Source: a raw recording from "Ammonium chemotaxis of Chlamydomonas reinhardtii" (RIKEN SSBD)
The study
A Petri dish assay asks how this swimming green alga responds to ammonium. Wild-type strains, motility, phototaxis and ammonium-transport mutants, and AGG1 transgenic lines were photographed over about a day. In the published protocol, cells (10^6 per ml) lie in ammonium-free liquid about 2 mm deep under even white light, between one agarose block with 21 mM NH4Cl and one with none; a gradient develops by diffusion.

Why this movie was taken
It is one of three similar series archived as the ammonium-transporter mutant amt4- (CC-4042). Four dishes (2 by 2) are seen from above, each with blocks at top and bottom. The ammonium block is not marked, and whether all four dishes hold this strain and treatment is unknown. Green is the algae's own pigment and reflects local cell density, from movement or growth; single cells are not resolved. Frames 1, 2, 3, 5 and 9 are at 0.0 (setup), 3.1, 5.6, 12.4 and 24.3 h; the others are black. About 240 µm per pixel, estimated. Dishes were cropped, centred and rescaled; small shifts remain, and exposure, tint and glare vary.

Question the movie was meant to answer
Does the distribution of amt4- cells between the two blocks change over about 24 h, and if so when and where?

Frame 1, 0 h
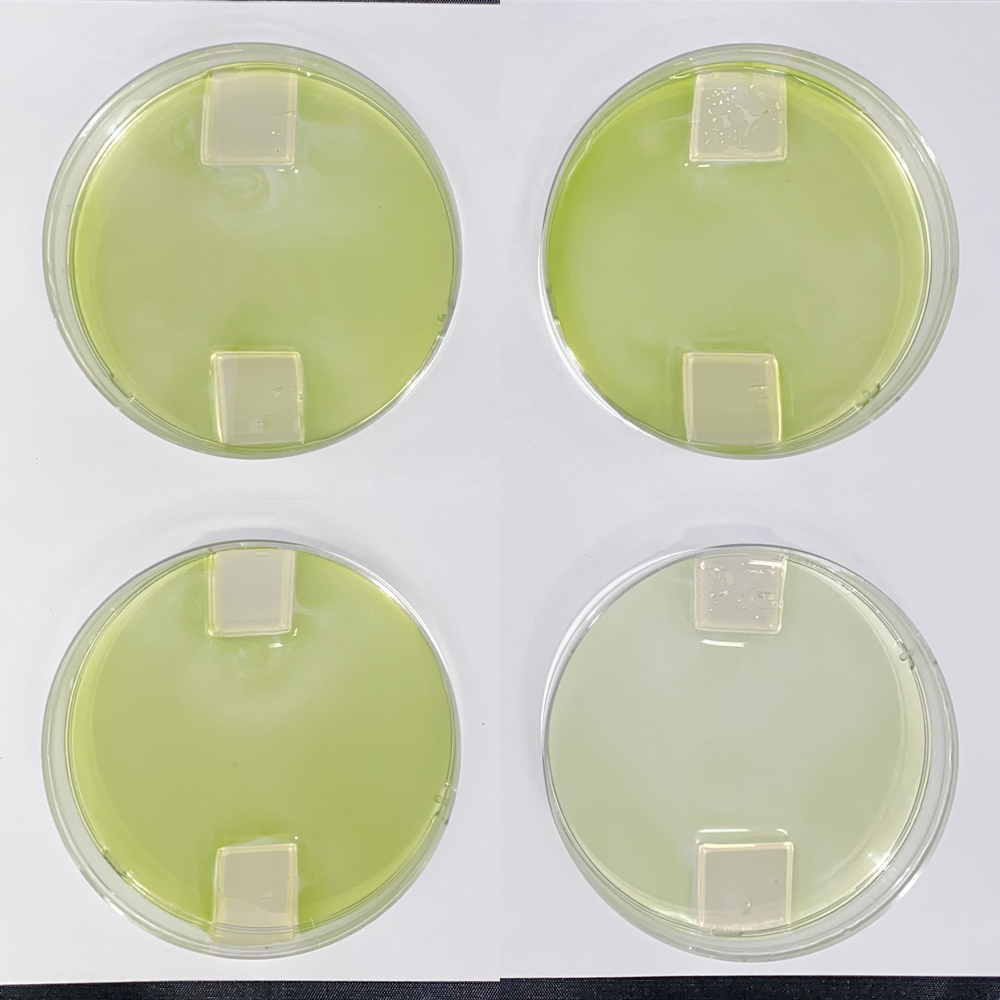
The system is a population of Chlamydomonas, green algae about 10 µm long that pull themselves through water with two flagella, typically at around 100 µm/s in other studies. Ammonium is their preferred nitrogen source and, in wild-type vegetative cells, an attractant. AMT-family membrane proteins carry it into the cell; AMT4 is one of several, so an amt4- mutant probably keeps some uptake. The experiment asks whether these cells still steer up an ammonium gradient, which would suggest AMT4 is dispensable for sensing.

Ammonium should now be starting to leave one agarose block. Diffusion would carry it only about 2 cm in a day, so the gradient should be steepest near its source, while a cell could in principle swim the roughly 4 cm between blocks in minutes if it held its course.

At setup, chlorophyll shows cells throughout the liquid, with no strong accumulation at either block. They are not evenly mixed: paler swirls lie below the upper block in the two left dishes, cells are denser along one side of the upper-right dish, and in every dish but that one the lower half already carries slightly more pigment, by roughly 10 to 20%. Pouring and block placement probably caused this, though early swimming or bioconvection could contribute. The lower-right dish is much paler, so it holds fewer cells or less chlorophyll per cell. Later changes must be judged against each dish's own start.

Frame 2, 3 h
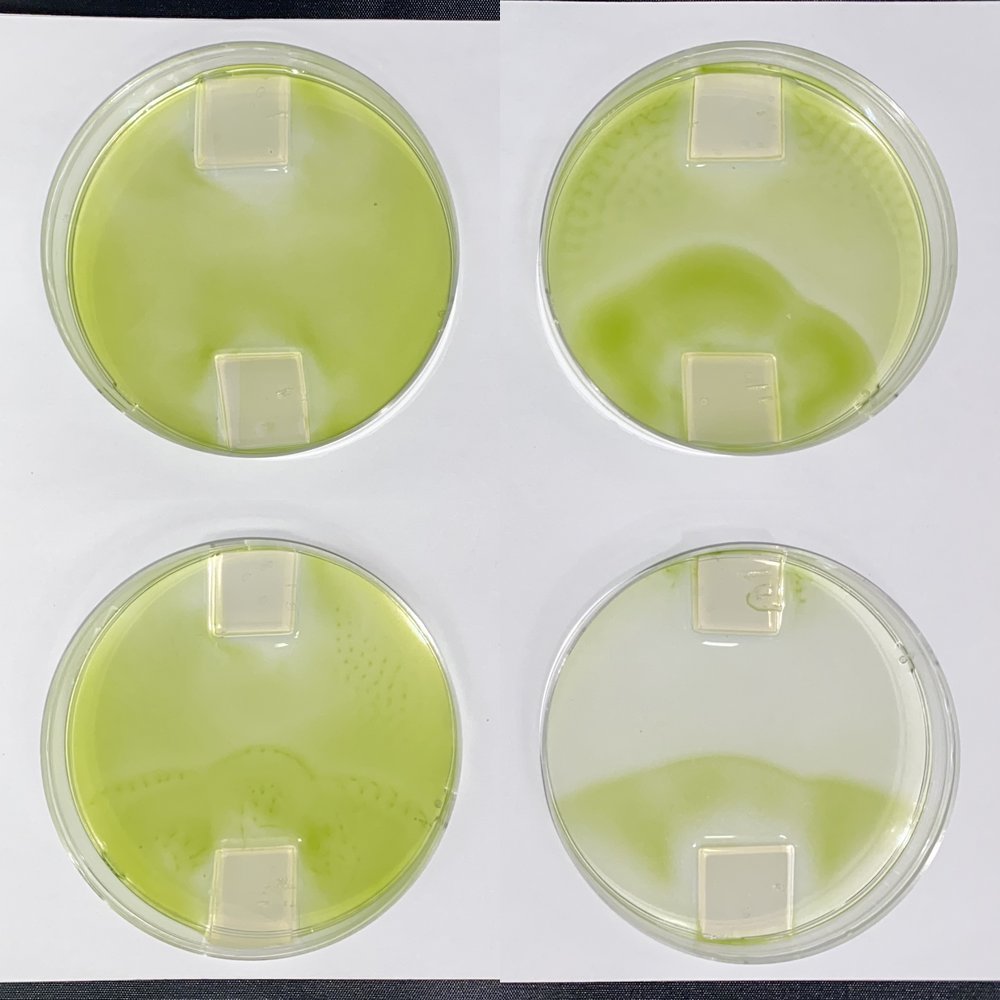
In at least two dishes, the cells have gathered into a broad arch around the lower block. Both right-hand dishes show this, and in the pale one the far half has lost roughly a third to a half of its pigment signal while the near half gained. Growth cannot thin that half, so this is redistribution, probably by swimming toward ammonium from the lower block. If these are amt4- cells, AMT4 is not essential for that response. Some cells in the pale dish instead collect in small tufts where the upper block meets the wall, so a rim or block may hold cells for other reasons. The lower-left dish shows a weaker arch; the upper-left has only slight greening around the lower block.

The cells stop short of the block, leaving paler water around it. A similar pale zone has opened beside the upper block in the upper-left dish and, more faintly, at upper right, so liquid or solute leaving the gel probably displaces cells at either block; avoidance of the highest ammonium remains possible at the source. The arch's outer edge lies 2 to 2.5 cm out, so my diffusion-only estimate probably understated the reach: slow flow may spread ammonium, or cells may sense its dilute leading edge.

Dotted clusters in the upper-right and lower-left dishes resemble bioconvection plumes, in which upward-swimming cells crowd and sink, supporting active motility.

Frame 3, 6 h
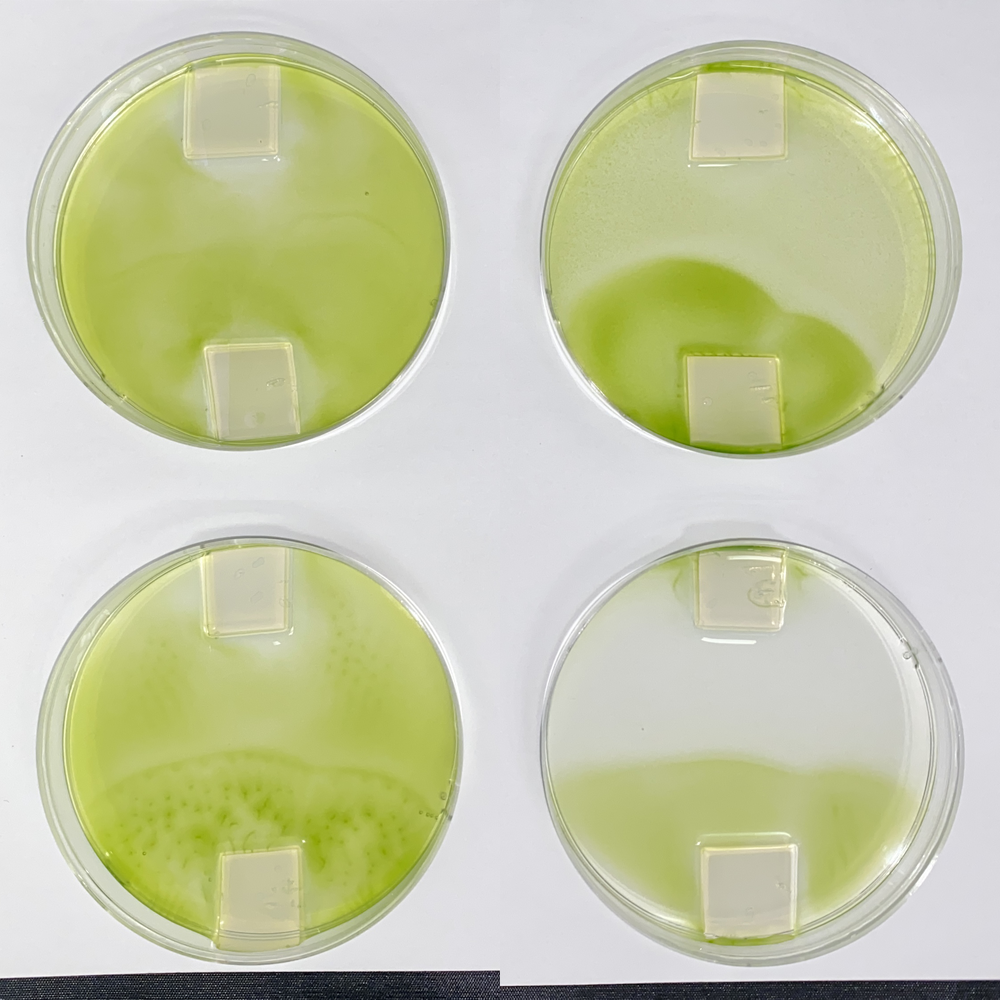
The cells are now closing in on the lower block. In the upper-right dish they have filled most of the pale water inside the arch and crowd along the block's edge, so lasting avoidance of that zone looks unlikely there. Perhaps the block has released enough ammonium to lower a repellent concentration, or early outflow has weakened. The lower-right arch has evened into a broad band, though some pale water remains beside its block. Behind both arches the far half keeps paling, so cells are still leaving it.

The arch's outer edge has hardly moved, and in the upper-right dish has drawn inward by a few millimetres, so it is not simply following a spreading front. Cells there may be consuming ammonium as it arrives, keeping the gradient short.

The lower-left cells favour the lower half only modestly, by about a quarter against a fifth at setup, but dense clusters have multiplied there; crowding probably drives stronger bioconvection. Upper-left cells show a faint, broad arc and a similarly small bias. The upper-right dish's far-side plumes have given way to fine grain, perhaps cells settling or sticking to the floor.

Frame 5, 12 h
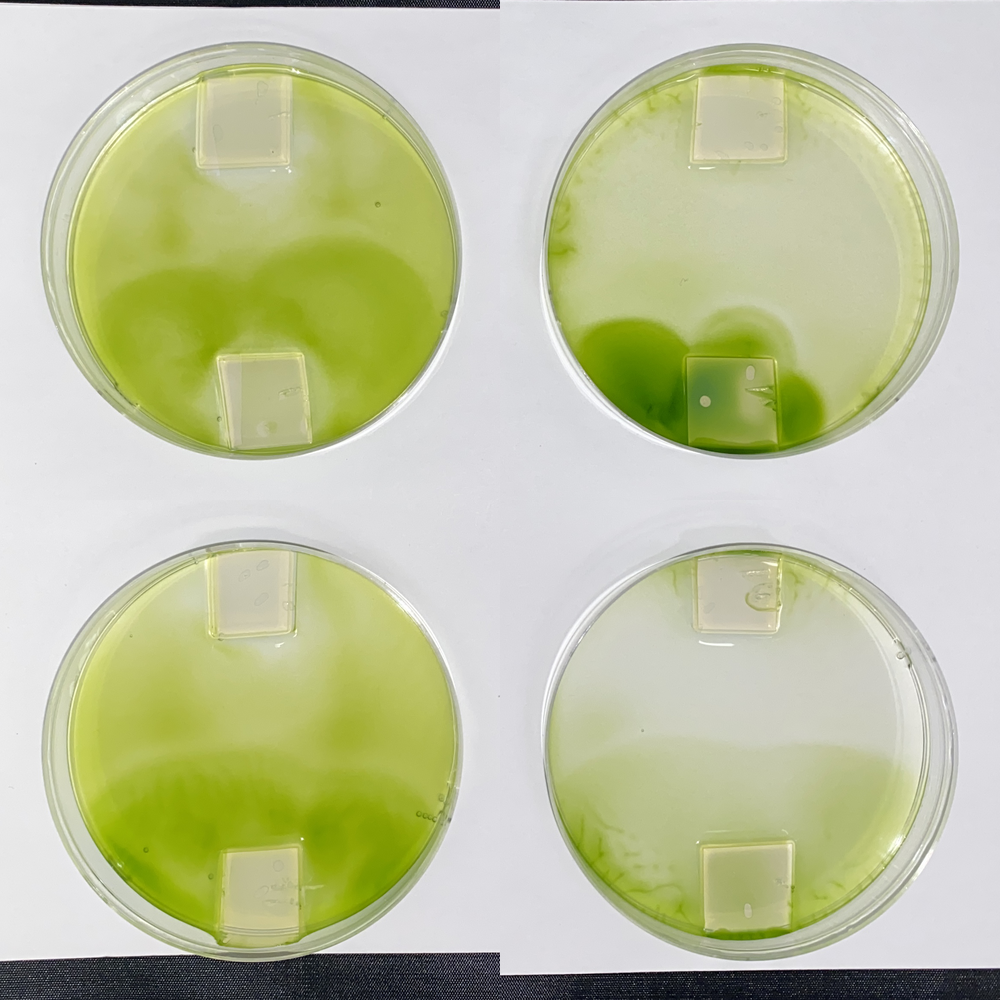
In the upper-right dish the population has contracted around the lower block, its broad arch shrinking into dense lobes with a faint outer ring. The block has darkened, most strongly on the side of the largest lobe, so cells have probably swum into the film beneath it. If they consume ammonium faster than the block supplies it, the attractive zone would shrink toward the source; a draining block or flow driven by the crowd could add to this.

In both left dishes the half around the lower block has greened by about 40% since 6 h, while the far half and its rim have hardly paled. Swimming alone should have drained them, so much of the gain is probably growth and new chlorophyll where ammonium has arrived; in other work, nitrogen-starved cultures gained half again their fresh weight within 5 h of resupply [PMC4320484]. The clear two-lobed arch at upper left may therefore mark where ammonium has reached as much as a delayed chemotactic response. The lower-left dotted plumes have merged into smoother bands.

In the lower-right dish the band has thinned while cells gather along the rim and probably under the block. Branched tufts stand beside both blocks there, but at upper right only on the far-side rim and side wall, so attachment or light probably also matters.

The upper-right far-side grain has largely faded, which weakens my suggestion of lasting attachment there.

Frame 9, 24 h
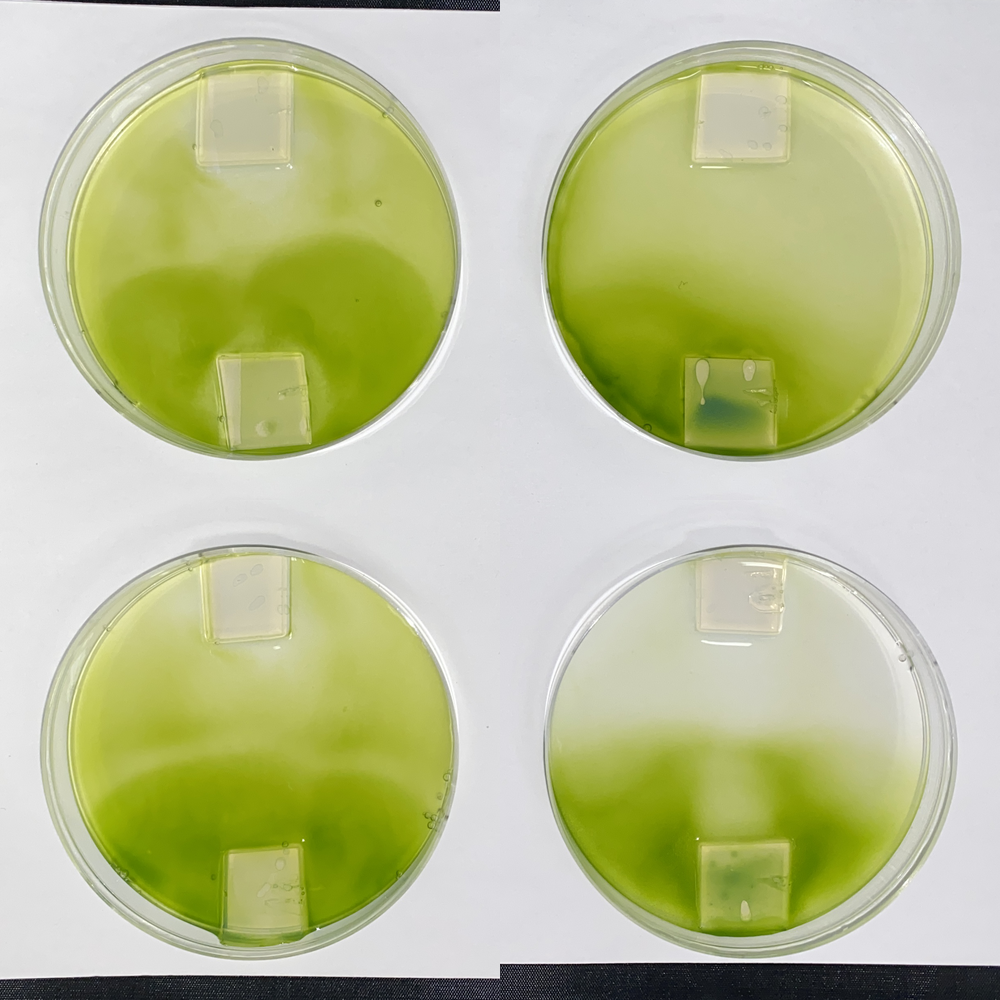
The cells still favour the lower block in all four dishes, so the bias seen by 3 to 12 h lasts a full day. If these are amt4- cells, losing AMT4 does not abolish the response, though only the early right-hand gathering shows it cleanly.

In the lower-right dish, the block-side half has greened strongly while the far half stays pale. Cells leaving the rim and its branched clusters may contribute, but so much added chlorophyll probably also reflects division and pigment synthesis on ammonium, so late density is not purely chemotaxis. Dark patches suggest cells beneath the block; the pale strip in front is unexplained.

The upper-right crowd has loosened into a broad slope and the far half has greened, probably because the gradient is flattening and cells are multiplying. My 12 h picture of a shrinking attractive zone therefore described a passing phase, and the vanished rim clusters argue against lasting attachment.

In the left dishes the outlines barely moved, but the block-side halves deepened by nearly a fifth and the pale gaps beside the lower block largely filled, while the far halves changed little. Continued growth on local ammonium with little long-range swimming would fit. Many far-side cells may have settled or slowed, or, short of nitrogen, begun turning into gametes, which lose their attraction to ammonium in other work [PMC4844308].

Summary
The system is a population of swimming Chlamydomonas whose distribution depends on how cells sense and swim along a nutrient gradient, and later on growth. At 0 h, cells filled all four dishes unevenly, three of them slightly denser in the lower half. By 3 h they had gathered in arches around the lower block in both right-hand dishes, as the far half of the paler one thinned, with a weak arch at lower left. By 6 h both right-hand far halves had paled further, cells were moving in toward the block at upper right, and the lower-left crowd formed dotted clusters resembling bioconvection plumes. By 12 h upper-right cells had packed into lobes beside and probably beneath the block, while both left dishes had greened around theirs without visible loss from the far half. By 24 h the lower-block bias remained everywhere, but the upper-right crowd had spread and the lower-right block half had greened strongly. Swimming toward ammonium best explains the early right-hand gathering. Local consumption probably reshaped the gradient, and growth probably built much of the left-hand pattern from 12 h and the lower-right one at 24 h.

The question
Yes, the distribution changes, but the movie answers only partly. Cells accumulate around the lower block clearly by 3.1 h in the right-hand dishes; both left dishes are only weakly biased by 5.6 h and strongly by 12.4 h, and the bias persists at 24.3 h. Arches centred on that block suggest something it releases attracts them. If it holds ammonium and these are amt4- cells, AMT4 is not essential for the response, in line with a published statement that a strain lacking AMT4 performs chemotaxis normally [PMC11621555]. However, the ammonium block is unmarked, dish identities are unconfirmed, and no wild type is identified for comparing strength. All four dishes share an orientation, as do the two companion series, so light bias is not fully excluded, and growth confuses the left dishes from 12 h and all dishes at 24 h.

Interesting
1. In both left dishes the block-side half greens by about 40% between 6 and 12 h while the far half hardly pales, and far-side patches keep much the same pattern from 3 to 24 h. Local growth on ammonium, with many far-side cells settled, slowed or turning into unresponsive gametes, could explain this. Moderate confidence. Counting cells and chlorophyll per cell in each half, and tracking swimmers, would test it.

2. The upper-right crowd shrinks toward the block by 12 h, then spreads by 24 h; the dish in the same place does the same in a companion series filed under this strain. Cells may first consume ammonium as fast as it arrives, then lose the gradient or their sensitivity. Low to moderate confidence. Measuring ammonium across the dish, varying cell density and retesting 24 h cells in a fresh gradient would separate these.

3. Branched clusters stand beside the upper block at lower right from 3 to 12 h, and by 12 h also beside its lower block and along the upper-right dish's far rim, but are gone by 24 h. Reversible attachment, a light response or flow along the meniscus could cause them. Low confidence. Close-up time-lapse with changed light direction and a flagella-less mutant would help.

